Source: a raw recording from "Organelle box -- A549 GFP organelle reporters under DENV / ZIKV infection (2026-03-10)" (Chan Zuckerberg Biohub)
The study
Live A549 human lung adenocarcinoma cells, each well carrying one GFP-tagged organelle marker, were imaged in 3D every 6 h on a spinning-disk confocal, uninfected or after dengue or Zika virus was added.

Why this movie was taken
It is one of many fields collected to follow organelle markers under infection, and was not chosen for what it shows. This is one of 15 Zika fields with this marker, all in well D3; the same marker was filmed in dengue (C3) and uninfected (A3, B3) wells. Left: GFP-tagged ACTB, a marker for the actin cytoskeleton, as a maximum projection that may not span the whole cell depth; gamma 0.7, fixed contrast, brightest parts can saturate. Right: label-free phase reconstructed from brightfield, one plane. 0.353 µm per pixel. Only 4 frames, at 0, 6, 12 and 18 h after the first; filming began a few hours after virus was added, exact delay and dose not given. No channel reports which cells are infected. Cells can move, divide or detach unseen between frames. Bleaching, drift and focus are uncorrected. Fields of one well may overlap and are not independent replicates.

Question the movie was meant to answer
Do the GFP-ACTB signal, cell shape or cell number change over 18 h in a Zika-exposed well, and if so, how?

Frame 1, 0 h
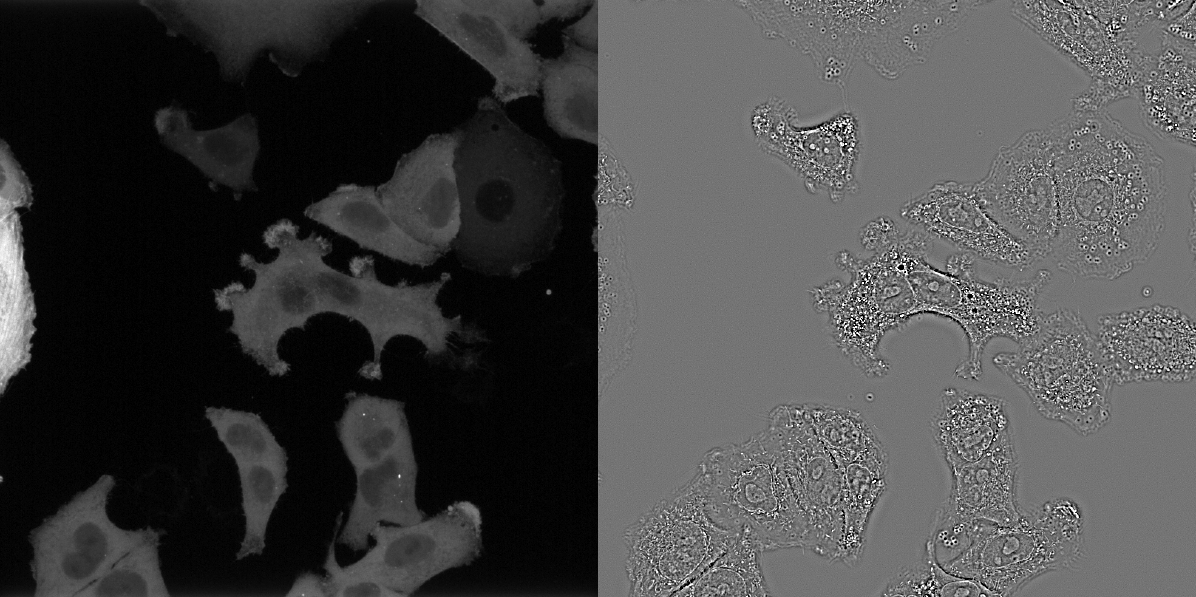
These A549 lung carcinoma cells crawl and spread by assembling beta-actin monomers into filaments. Branched networks push out lamellipodia and ruffles, while myosin-bound bundles pull against substrate adhesions. GFP-ACTB reports both filaments and unassembled monomer, so a diffuse glow need not mean filaments are missing. In other work, Zika virus remodels the ER into replication sites and can rearrange actin (in Sertoli cells, PMC8379325), and A549 cells begin to round about 24 h after infection at one particle per cell and later detach (PMC9431523). This series asks whether actin, shape or cell number changes over 18 h.

The cells are now mostly attached and spread, in small islands with open substrate between them. Most tagged cells hold GFP-ACTB diffusely in the cytoplasm, with darker nuclei. The central cell, which has two nuclei and no visible border between them, concentrates it in ruffled lobes on several sides, separated by smooth concave edges, a shape that suggests active protrusion between edges held under tension. The far brighter cell at the field margin carries parallel bundles resembling stress fibres, although it probably also expresses more tagged actin. Expression varies widely: several cells clear in phase, including two beside the central cell, have almost no GFP, so cells must be counted in phase. I see no widespread rounding or detachment, but infection may already be under way, and neither ruffles nor granular cytoplasm identifies infected cells.

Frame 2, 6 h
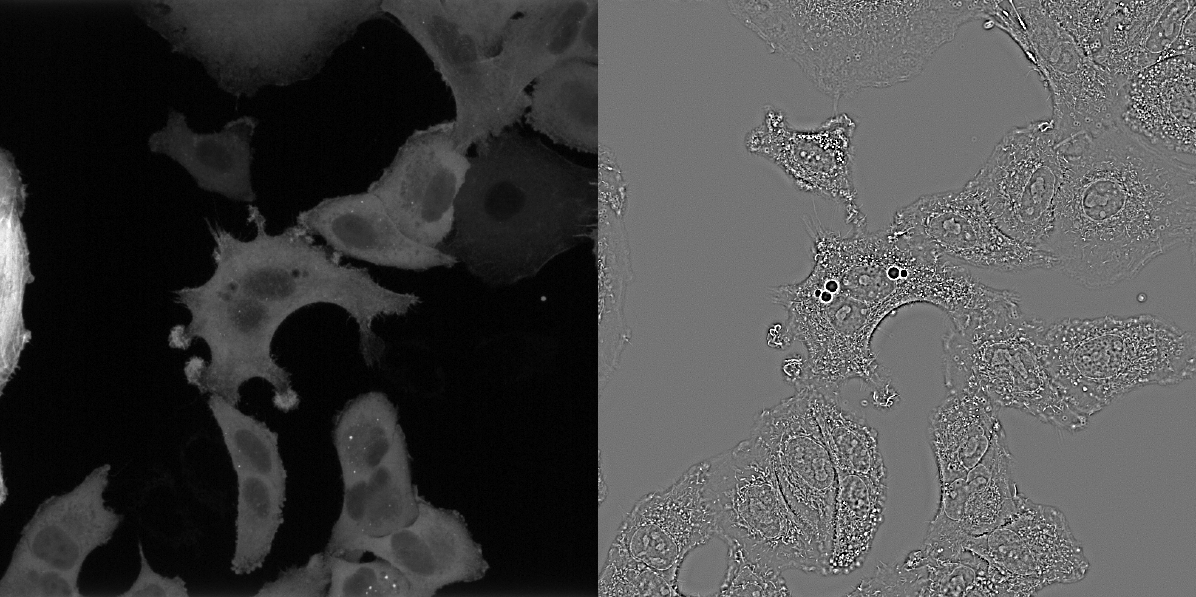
The central cell rebuilds its edge and spreads rather than losing actin: its footprint grows from about 2,100 to at least 2,500 µm². The ruffled lobes along its upper side give way to thin spikes and small tufts, probably filopodia or retraction fibres, so the GFP-ACTB-rich ruffles that remain sit mainly at the tips of its lower side, where some already stood at 0 h. The smooth concave edge between two arms persists, as expected if contractile actin bridges the anchored ends. Still no border shows between its two nuclei, which supports one binucleate cell.

Several round bodies about 2–3 µm across, high in contrast in phase, now stand beside these nuclei, and the larger ones clearly exclude GFP-ACTB. Only smaller dark bodies, under about 2 µm, were present at 0 h, so they have enlarged or formed anew. They could be vacuoles, perhaps from macropinocytosis at ruffles, or lipid droplets; they are dark where nucleoli are pale, which leans towards fluid, though focus can reverse this. Zika induces vacuoles in neural progenitors (PMC9555206), but similar dark bodies occur in an uninfected well of this experiment, so they cannot establish infection.

Elsewhere, cells crawl and spread, bringing islands into closer contact. The bright cell keeps its bundles, and I see no widespread rounding, clear cell loss or overall GFP-ACTB change.

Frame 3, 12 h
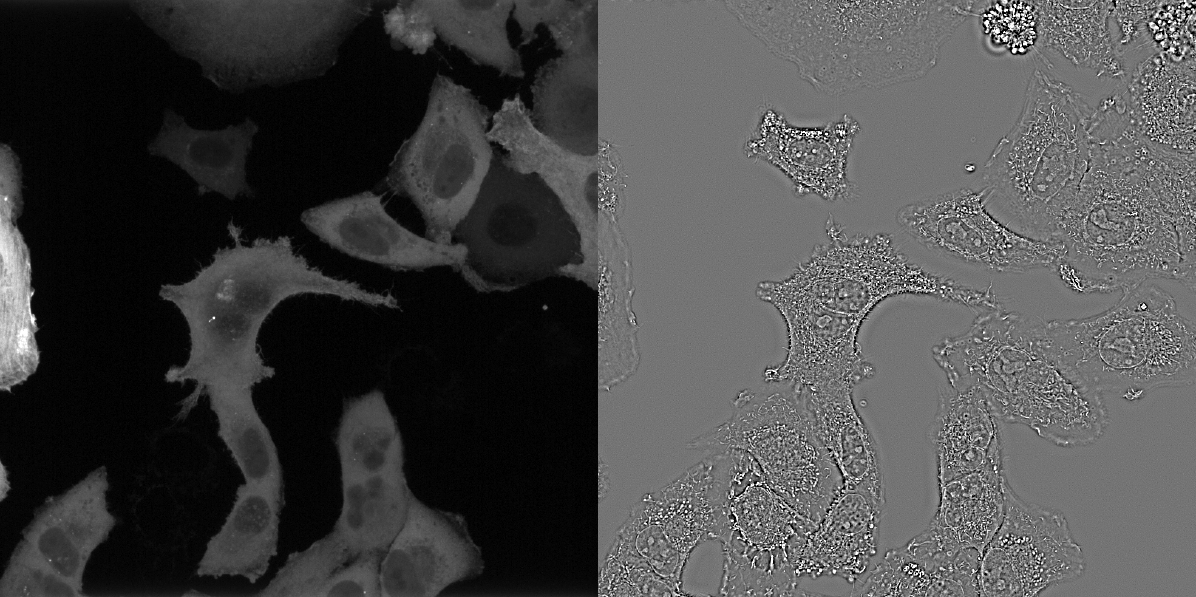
The first probable cell deaths appear: two cells at the upper edge are now round clusters of blebs in phase, and one carries clumped GFP-ACTB. This fits apoptosis, in which myosin contracts the actin cortex and drives blebbing. Thin strands still tie both to the substrate, so they look like cells that rounded in place rather than floating debris. Mitotic rounding usually looks smoother, but an uninfected cell in this experiment rounds into two granular, blebbed lobes in what looks like division, so a single frame does not settle it. Zika could be the cause, as could background death.

Most cells remain spread and motile. Two neighbours that touched at 6 h have pulled apart, leaving thin GFP-ACTB strands across the gap, probably retraction fibres from former contacts. A brighter cell has moved in around the dim one, ruffled at its tip. The central cell has drawn one arm into a long, tapered process, and its footprint has shrunk to about 1,900 µm². The narrow two-nucleus body below it now has a waist between its nuclei, as if two cells are separating.

The central cell's round phase bodies are gone, so they were transient, which fits macropinosomes better than lasting viral vacuolation; a small GFP-ACTB patch lies near its nuclei. Another cell now has small GFP-excluding vacuoles. GFP-ACTB shows no general loss.

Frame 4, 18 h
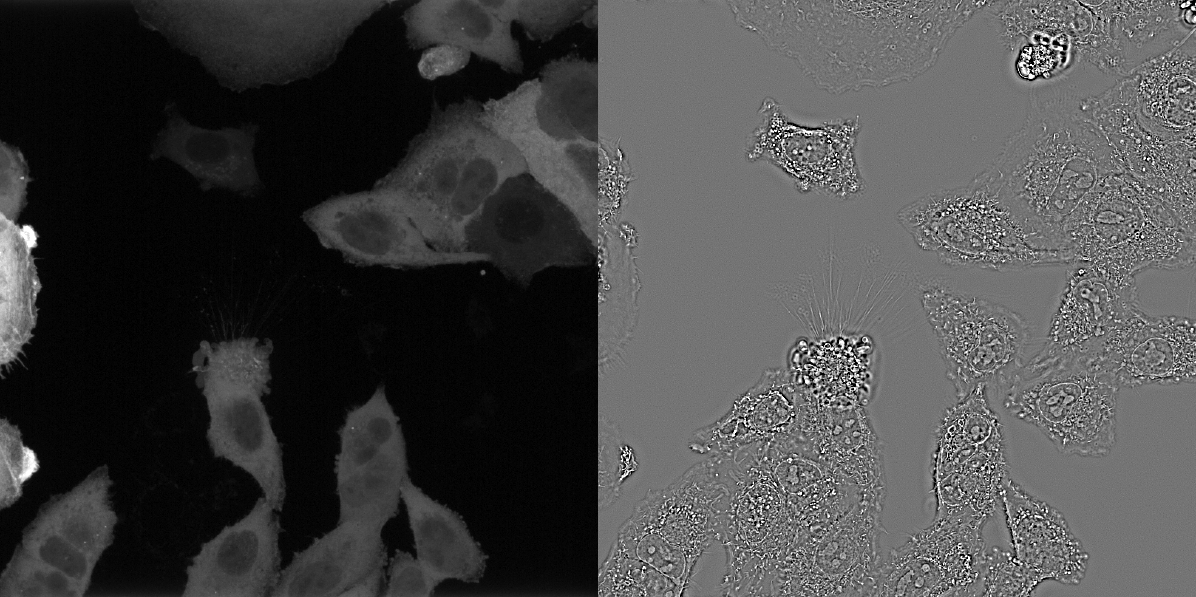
The central, probably binucleate cell has lost most of its hold on the substrate and collapsed. Its body, about 1,900 µm² at 12 h, is now a compact, blebbed mass of roughly 560 µm² against the neighbour below, and a fan of thin, faintly GFP-ACTB-positive strands up to about 35 µm long crosses its former footprint. These are probably retraction fibres, left where adhesions held while actomyosin pulled the body in. Such fibres form both in mitosis and when interphase cells lose adhesion (PMC10165398), and a dividing-looking cell in an uninfected well here carries the same fan with pale blebs, so neither feature tells them apart. The coarse texture, like that of the upper cells at 12 h, leans towards early death, but with no later frame I cannot exclude division or recovery.

One blebbing upper cell persists as a smaller, still GFP-ACTB-rich clump, which supports death; only a bright fragment of a body remains at the field corner near the other's place. The bright cell keeps its bundles, with a dense ruffle on its side and spikes along a partly withdrawn edge, and a second bright cell, also with a dense ruffle, has advanced into the field below it. The separated neighbours have closed their gap, and the narrow two-nucleus body is now two cells.

GFP-ACTB shows no general loss. Most cells remain spread, and weakly tagged cells have increased from two to four on the right, and apparently from two to three at the lower left, by division or migration. Rounding and blebbing are thus confined to a few cells, and blaming Zika requires infection labelling.

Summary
A549 cells keep their shape by balancing actin-driven protrusion against actomyosin tension anchored at adhesions. At 0 h most cells are spread, with diffuse GFP-ACTB, a few ruffled edges and stress-fibre-like bundles in one very bright cell. By 6 h the central, apparently binucleate cell has spread further, lost the ruffles on its upper side while keeping those at its lower tips, kept its concave, probably tension-bearing edge, and gained round bodies of 2–3 µm that partly exclude GFP-ACTB. These are gone at 12 h, when the cell has drawn out a tapered process. Two cells at the upper edge are then blebbed, consistent with apoptosis, and neighbours have separated, leaving thin strands between them. By 18 h those neighbours have rejoined, while the central cell has collapsed from about 1,900 to 560 µm² of footprint, a blebbed mass trailing probable retraction fibres over its former footprint. It probably contracted rather than simply detached, since strands stayed anchored. Most other cells remain spread, with ordinary-looking diffuse GFP-ACTB.

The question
The movie answers this partly. GFP-ACTB shows no general loss or shared reorganisation: the typical signal of tagged areas falls about 7% from 0 to 18 h, within the range of three uninfected fields (a 16% fall to a 16% rise), although diffuse monomer could hide filament changes. Shape changes strongly in a few cells: two blebbing at 12 h, one of them a smaller clump at 18 h, and the central cell collapsed at 18 h. Cell number shows no clear net decline, and weakly tagged cells increase, but cells cross the borders and I made no full count. Cells cover 49% of the field at 0 h, 59% at 12 h and 57% at 18 h. Coverage grew by 9–17% in this and two other Zika fields, against 30–39% in three uninfected fields. That hints at slower growth or spreading, or early losses, in the Zika well; the fields share one well, start at different densities and were few. Whether Zika caused the blebbing or collapse is not answered, because infection is unlabelled and a blebbed, fibre-trailing cell also appears in an uninfected well, apparently dividing. In other work, A549 cells begin to round about 24 h after Zika infection at one particle per cell (PMC9431523), so this movie may end near the start of visible damage.

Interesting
1. The central cell has round bodies at 6 h, loses them by 12 h and collapses by 18 h. They could be macropinosomes, virus-related vacuoles or lipid droplets, and may have nothing to do with the collapse; similar dark bodies occur in an uninfected well. Confidence in a link is low. Fluid-phase dextran, a lipid dye, viral-antigen staining and imaging every few minutes would test it.

2. The narrow two-nucleus body below the central cell develops a waist between its nuclei at 12 h and appears as two cells at 18 h. It may be sister cells finishing separation, or neighbours whose border was hidden. The separation is fairly clear, its cause uncertain. A membrane marker with midbody staining would decide.

3. Two weakly tagged cells right of centre are four at 18 h, suggesting continued division in the exposed well, although immigration is possible. Confidence is moderate to low. Nuclear tracking with an infection reporter would show whether dividing cells are infected, and whether tagged-actin level matters.

